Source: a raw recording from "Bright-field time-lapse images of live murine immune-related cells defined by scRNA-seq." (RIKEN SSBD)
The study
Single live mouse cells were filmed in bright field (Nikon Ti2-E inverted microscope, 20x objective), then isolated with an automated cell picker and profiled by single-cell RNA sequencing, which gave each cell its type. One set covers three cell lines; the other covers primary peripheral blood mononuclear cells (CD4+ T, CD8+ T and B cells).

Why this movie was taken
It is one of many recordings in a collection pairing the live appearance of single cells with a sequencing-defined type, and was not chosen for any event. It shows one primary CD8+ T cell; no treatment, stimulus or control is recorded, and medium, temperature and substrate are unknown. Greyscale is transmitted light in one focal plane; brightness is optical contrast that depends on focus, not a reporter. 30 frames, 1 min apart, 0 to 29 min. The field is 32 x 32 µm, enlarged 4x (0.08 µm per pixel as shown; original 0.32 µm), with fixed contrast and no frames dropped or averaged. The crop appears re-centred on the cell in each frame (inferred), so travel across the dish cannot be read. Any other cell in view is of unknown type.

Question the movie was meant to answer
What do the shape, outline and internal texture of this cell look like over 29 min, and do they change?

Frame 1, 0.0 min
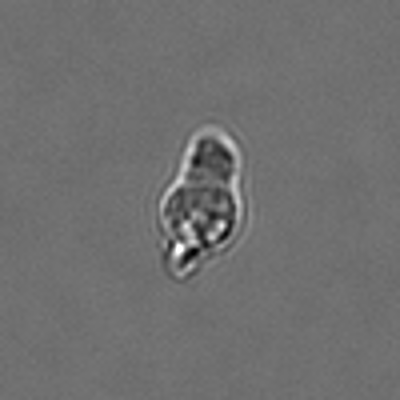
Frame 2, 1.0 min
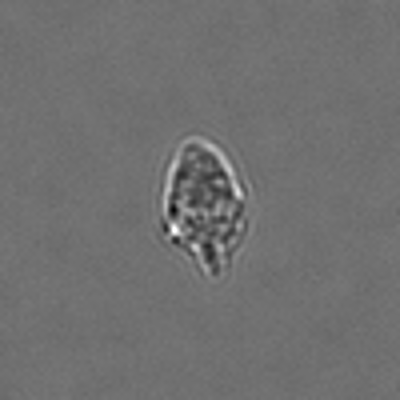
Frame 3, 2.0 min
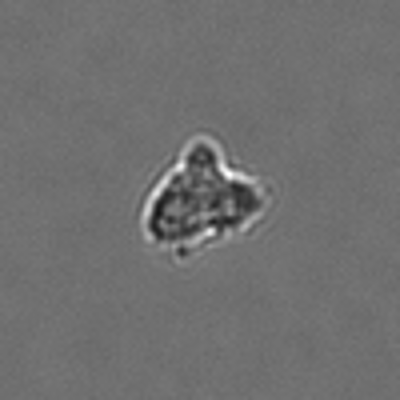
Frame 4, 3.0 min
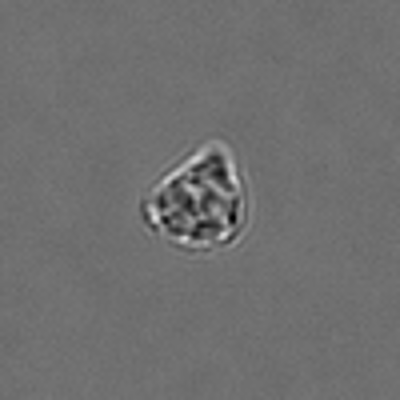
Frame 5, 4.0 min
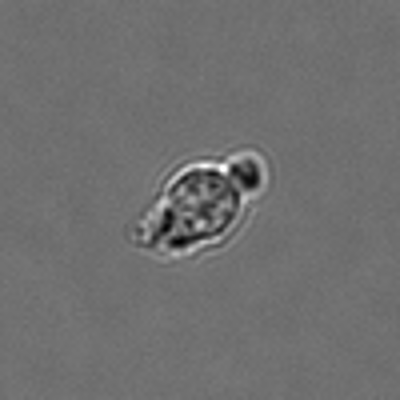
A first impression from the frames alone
Front and rear textures look reversed for a crawling T cell: the smooth, fine-textured pole trails and the coarse, tethered-looking pole leads. Seen: the smooth, rimmed pole stays on the same side for 29 min and is usually finely textured, while ridges, granules and stalks gather at the opposite pole. The notes, using background slip, place the granular pole in front. Established: organelles usually collect in the uropod, and the front is usually a smooth, organelle-poor protrusion. Inference: either the granules are surface ruffles and the lobe is an unusual clear uropod, or the lobe is the cell's true front and the cell is being carried backward. T cells are known to orient and crawl upstream under flow, so a weakly attached cell pointing upstream while drifting downstream would look like this. The notes raise reversal at 0 min but then settle it from travel alone, which shows direction of movement rather than molecular polarity.

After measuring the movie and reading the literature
T cell's ragged end leads, knob trails
In all 29 one-minute steps this T cell moves with its broad, ragged end in front and a smooth knob behind, which matches the usual layout of a crawling T cell, although how much of its very straight run is drift could not be tested.

What cannot be tested comes first: there is no marker of front or rear and no passive object in the field, and the medium and flow are unknown. Which end is the molecular front, and how much of the run is drift, are inferences.

What is seen is clear. With the cell masked out, the background shows movement toward the ragged pole in 29 of 29 intervals; a synthetic test fixed the sign and two-minute shifts add up in 28 of 28 cases. The cell covers 297 um at 10.4 um/min, almost straight. The leading interior is coarser in 26 of 29 steps, but travel is always downward and smaller up/down biases occur in other movies, so that number is weak alone. The smooth knob with its neck and the broad ragged edge are plain by eye.

That layout is ordinary. A review describes a broad leading edge with ruffling filopodia and a narrow uropod behind (PMC2276041), and another paper a ruffling front with a retracting tail. The knob is often wider than the quoted 3 um (median 4.9 um). Endo-lysosomes do gather in the uropod of mouse CD8+ cells, but coarse bright-field contrast may equally be surface ruffles (inference).

If the cell drove itself toward its lobe while a steady drift carried it back, a tilted lobe should bring a sidestep toward the lobe. The opposite is seen (rho -0.73). It survives separate modelling of pivoting, removal of unclear frames, and use of raw background slip only. This disfavours reversal under steady drift; a flow that changed direction could still give the same sign. The only other polarised, travelling cell opened, also CD8+, leads with its ragged fringe in 21 of 22 large steps, in all four image directions, although its interior texture shows no front/rear difference (10 of 23). Two cells are the whole sample.

Several results limit the reading. Knob tilt does not reliably predict the next step (rho -0.23, or -0.09 by a second estimate), so the knob may simply trail. Heading varies only 0.29 as much as tilt. Two round cells on other plates drift 51 and 145 um. Near-integer shifts suggest travel may be measured against the camera. I put ordinary polarity with crawling, perhaps plus drift, at about 70%, largely passive drift of a polarised cell at 18%, and true reversal at 7%. The record says nothing on the point. The movie adds a label-free example of known T-cell polarity.

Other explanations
1. Polarised cell largely carried by drift, knob trailing passively (about 18%). For: straightness 0.98; tilt follows the last step and does not predict the next; slope 0.29; round cells in plates 7 and 4 drift 51 and 145 um, the latter up to 11.9 um/min at straightness 0.93. Against: ordinary T-cell speed; polarised shape throughout. The sidestep test does not exclude it.

2. Reader's reversal: smooth lobe is the true front, cell swept backward (about 7%). Under steady drift, self-drive toward the lobe predicts sidesteps toward the lobe; the opposite is seen. Limit: if flow itself changed direction, a passively aligned cell could give the observed sign, so this is disfavoured and not excluded. Shape (necked knob; fan-shaped ragged edge at frame 3) and plate8_15 also speak against it.

3. Stage or dish drift with a stationary cell (about 3%). For: near-integer shifts, so travel may be relative to the camera. Against: two plate 1 cells show under 4 um net shift. Plate 5 cannot be checked.

4. Registration sign error (under 1%): excluded by checks.

5. Oblique light or focus as the whole cause of the two-pole look (about 2%): cannot be excluded for the texture number in this movie; would not make a necked knob.

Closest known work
PMC2276041 (passages opened; nearest): broad, ruffling leading edge and 3-5 um uropod in migrating T cells in 2D and 3D; fastest individual means 15 um/min in 3D. Same layout, similar speed; different substrate knowledge and markers. Nothing new remains beyond one more label-free example.

PMC2808253 (passages opened): lamellipodium extends, uropod retracts; ruffling front. Different: human T-cell line, ICAM-1, CXCL12, drugs.

PMC10651737 (passages opened): upstream crawling on ICAM-1, adherent front, raised uropod as wind vane. Different: imposed flow and real upstream progress; no backward carriage in the passages read.

PMC6527389 (passages opened): CD4+ cells go upstream on ICAM-1, downstream on VCAM-1. Different: known flow.

PMC13503823 (passages opened): endo-lysosomes gather at the uropod of naive mouse CD8+ cells. Supports the reader's organelle premise; but seen by dye and electron microscopy, not bright field.

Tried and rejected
Registration limited to +/-30 px hit its edge and failed in many intervals; full-range masked correlation worked in 29/29. Cross-movie background matching: inconclusive (r 0.28-0.41). Rim-inclusive texture by heading: unreliable, round cells also score. Automatic fringe vector: clear in plate8_15, uninformative in the main movie (13/18, shuffle 0.76) and in round cells. Sideways drive from outgoing steps alone: 1.5 um/min, CI -0.8 to 4.1, not significant. Cell length vs speed: none (rho 0.01). Speed falls from about 11 to 8.6 um/min; cause unknown.

Could processing have made it? No averaging was used. Recentring hides travel, but raw slip without any centroid gives the same result (3.8, CI 1.3 to 6.3). The crop removes neighbours, which is why drift is untestable. One-minute sampling may hide turns. Upscaling does not affect direction.

